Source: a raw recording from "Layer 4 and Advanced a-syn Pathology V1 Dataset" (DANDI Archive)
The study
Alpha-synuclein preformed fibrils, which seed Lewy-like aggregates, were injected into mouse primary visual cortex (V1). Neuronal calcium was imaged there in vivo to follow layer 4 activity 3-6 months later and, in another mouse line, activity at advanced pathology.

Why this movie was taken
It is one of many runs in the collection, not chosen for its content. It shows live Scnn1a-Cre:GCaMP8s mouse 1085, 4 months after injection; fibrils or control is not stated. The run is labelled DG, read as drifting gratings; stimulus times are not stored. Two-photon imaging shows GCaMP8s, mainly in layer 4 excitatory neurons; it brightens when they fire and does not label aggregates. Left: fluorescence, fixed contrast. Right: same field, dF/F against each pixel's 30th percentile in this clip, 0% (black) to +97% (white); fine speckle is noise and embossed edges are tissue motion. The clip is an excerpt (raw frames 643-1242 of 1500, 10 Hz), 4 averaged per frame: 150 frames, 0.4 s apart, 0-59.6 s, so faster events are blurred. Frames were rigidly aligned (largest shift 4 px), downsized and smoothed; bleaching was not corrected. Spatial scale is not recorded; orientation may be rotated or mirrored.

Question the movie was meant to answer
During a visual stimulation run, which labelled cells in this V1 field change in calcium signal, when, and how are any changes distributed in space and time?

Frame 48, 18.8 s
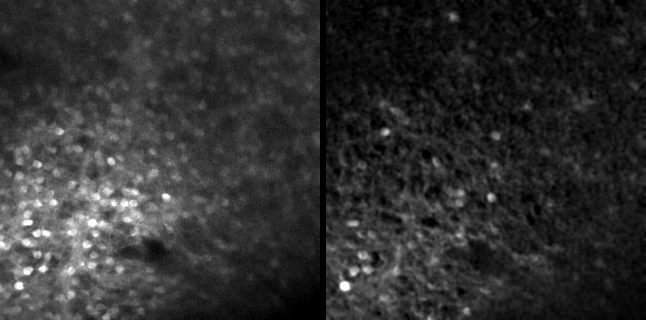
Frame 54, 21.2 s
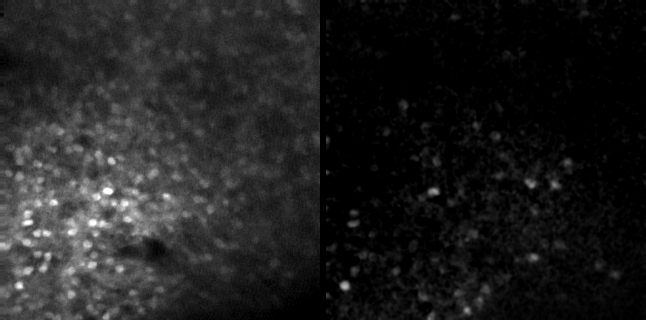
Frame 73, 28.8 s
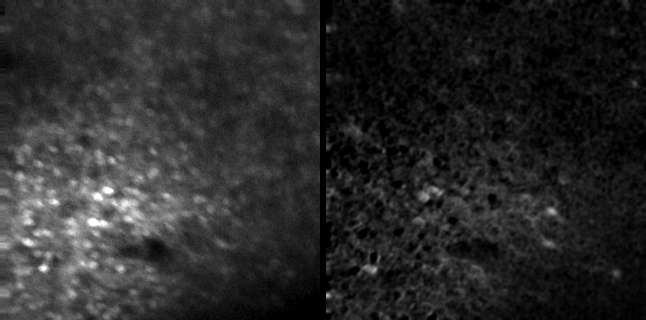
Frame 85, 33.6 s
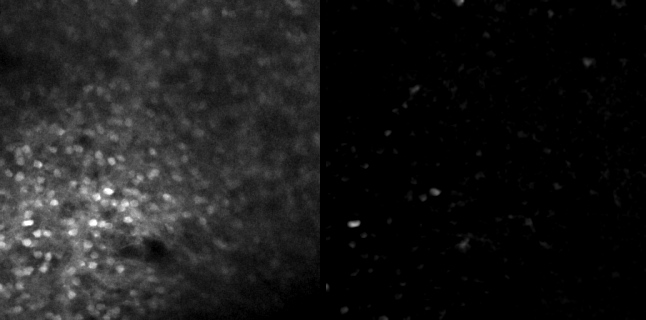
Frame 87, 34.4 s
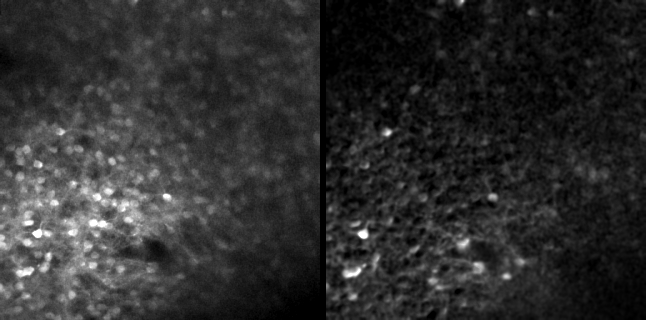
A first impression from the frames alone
A partly overlapping ensemble appears to return at 18.4, 34.4 and 58.8 s, always at the same phase of the 4 s cycle. Frames: the sparse-margin neuron is up at 18.4-18.8, 34.4-37.2 and 58.4-59.6 s. A soma matching the deep neuron is moderate at 18.8 s and strong at 34.4-35.6 and 58.8-59.6 s. The outer-margin neuron joins clearly at 18.4-18.8 and 34.4 s. An outer-side soma and one by the gap join at 35.6 and 58.8-59.6 s. The onsets lie about 16 and 24 s apart, both multiples of 4 s. The earlier notes linked only the sparse-margin neuron across two of these events. Established: layer 4 cells are orientation tuned and differently tuned cells are intermixed. Inference: a repeated grating may be driving similarly tuned, scattered cells; varying membership would reflect trial variability, or the ensemble could be intrinsic.

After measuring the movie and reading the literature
Two visual neurons share three active moments
In one mouse visual cortex movie pulsing on what looks like a 4-second stimulus clock, only 2 of 344 cell-sized regions passed the response threshold at all three moments picked out (about 18, 34 and 59 seconds), so a returning group of neurons is not shown and even the pair is only weakly beyond chance.

A returning ensemble is not shown. The three tests it needs came out weak, negative or impossible: block similarity is ordinary, 2 of 344 cell-sized regions pass threshold in all three events, and no stimulus log exists.

The reader saw cells light up together at 18.4, 34.4 and 58.8 s and proposed that a partly overlapping group returns on a 4 s cycle, perhaps with a repeated grating.

The clock is real. The whole field cycles every 4.0 s, with that period ranked first or second in 6 of 6 recordings from four mice. Its phase follows the raw run clock (R=0.88, p=0.0035) better than the clip start (R=0.51), so excerpting is an unlikely cause. A stimulus program started with imaging is the best inference. Additive screen light is unlikely, but a gain change or axial movement tied to the stimulus is not excluded. Single cells follow the clock only loosely.

The group is small. After local background subtraction, the sparse-margin cell (35, 40, 38% above baseline) and one deep cell (59, 59, 55%) rise in all three events. Clipping makes their equal heights unreliable. The brightest deep cell at 18.8 s is a different cell, nearly silent later; the outer-margin cells fade; the cells beside the vessel-like gap are strong only at 34.4 s. Of 9, 18 and 5 responders, two are common, and none at a stricter threshold.

Even the pair is marginal. Its correlation of 0.80 looks striking, but shifting traces by whole 4 s blocks produces some distant pair that high in 80% of runs. Sharing exactly three of 15 blocks is weakly unusual, p about 0.045 at two thresholds. As populations, the first two events are uncorrelated, the last two reach 0.28, and the triple ranks 12th of 455. Allowing for its selection, the overlap is unremarkable at three of four thresholds. The deep cell and an outer-margin cell also rise near 15.6 s, half a cycle off, so 'always the same phase' is wrong.

Shared tuning, shared arousal and coincidence remain open; none was tested directly. The clip holds 15 of about 37 blocks and stops about 1 s after the last event rises, so more repeats or late joiners could exist. The mouse's other fields opened do not match this one.

The nearest opened paper, PMC11015011, already shows grating-tuned ensembles recurring in mouse V1 layer 2/3 with a known stimulus; PMC8376248 does so against shuffles, and PMC6971207 measures grating tuning in this layer 4 line. Nothing here is established as new. Treatment is unstated, so no synuclein link can be drawn. No source paper was found.

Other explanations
(a) Chance plus selection of blocks by eye. For: pair correlation matched in 80% of block-shifted runs; triple-corrected p 0.35, 0.85, 0.04, 1.0. Against: the pair shares exactly 3 of 15 blocks, p about 0.045 at two thresholds. About 40% for the pair, 85% for the wider group.
(b) Arousal or movement. For: event 2 lasts about 7 s in ROI 7, spans two blocks and has the most responders (18); off-phase rise before event 1. Against: the three onsets lie on the grid. About 20%; no behaviour data, untested.
(c) Intrinsic ensemble replay. For: off-phase rise of ROIs 4 and 0. Against: little overlap. About 5%.
(d) Motion, focus or display. For: global jumps near frames 46-47 and 86-87, embossed texture, clipping. Against: residual shifts under 0.6 px, compact somata, persistence after local-annulus subtraction. Under 5% for ROIs 7 and 4; axial motion was not measured directly.

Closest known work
Nearest: PMC11015011 (passages read): layer 2/3 mouse V1, gratings in 8 directions for 2 s; stimulus-tuned ensembles recur with low trial-to-trial variability. Same: scattered cells recurring with gratings. Differs: L2/3, known stimulus, many trials. What is left as new here: nothing established.
PMC8376248 (passages read): L2/3 V1 ensembles tested by Jaccard similarity and shuffles, with 2 s gratings; some stable, some transient. Same: recurrence test. Differs: layer; ensembles there beat shuffles.
PMC6971207 (passages read): Scnn1a-Cre layer 4 V1 cells, 8 pseudo-random grating directions. Same: cell class, stimulus class. Differs: GCaMP6f endoscopy; no ensemble recurrence in passages read.
PMC7092962 (passages read): nearly all deep L2/3 and layer 4 cells respond to gratings. Differs: no ensemble recurrence in passages read.
PMC8643497 (passages read): striatal synuclein fibrils, L2/3 somatosensory cortex, raised activity and synchrony. Differs: area, layer, no gratings in passages read.

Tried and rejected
- First registration (a check failed; a check gave shifts spread within +/-0.5 px) was checked with a separate cross-correlation: same sub-pixel range, as expected for frames already aligned to whole pixels.
- Plain within-cell shuffle gave p<0.001 for the triple. Not relied on: it destroys shared motion and state effects and ignores that the triple was chosen.
- Pair correlation 0.80 as evidence: rejected after the block-shift test.
- Fixed direction order: lags 4 and 6 give -0.04 and 0.03; largest 0.13 at lag 11. Order not recovered.
- Following cells into the same mouse's other runs failed.
- Onset phase-locking R=0.39 (135 onsets) fell to 0.23 (104) without the three events, and suprathreshold activity then peaks at a different part of the cycle and is shallow.
- Data handling: clip start as the source of the clock fits worse. Averaging 4 raw frames slows apparent onsets by up to 0.4 s but cannot create a 40-raw-frame rhythm. The 30th-percentile baseline and display clipping distort amplitudes. The excerpt holds 15 of about 37 blocks and ends about 1 s after event 3 rises, so late joiners and other repeats are unseen.

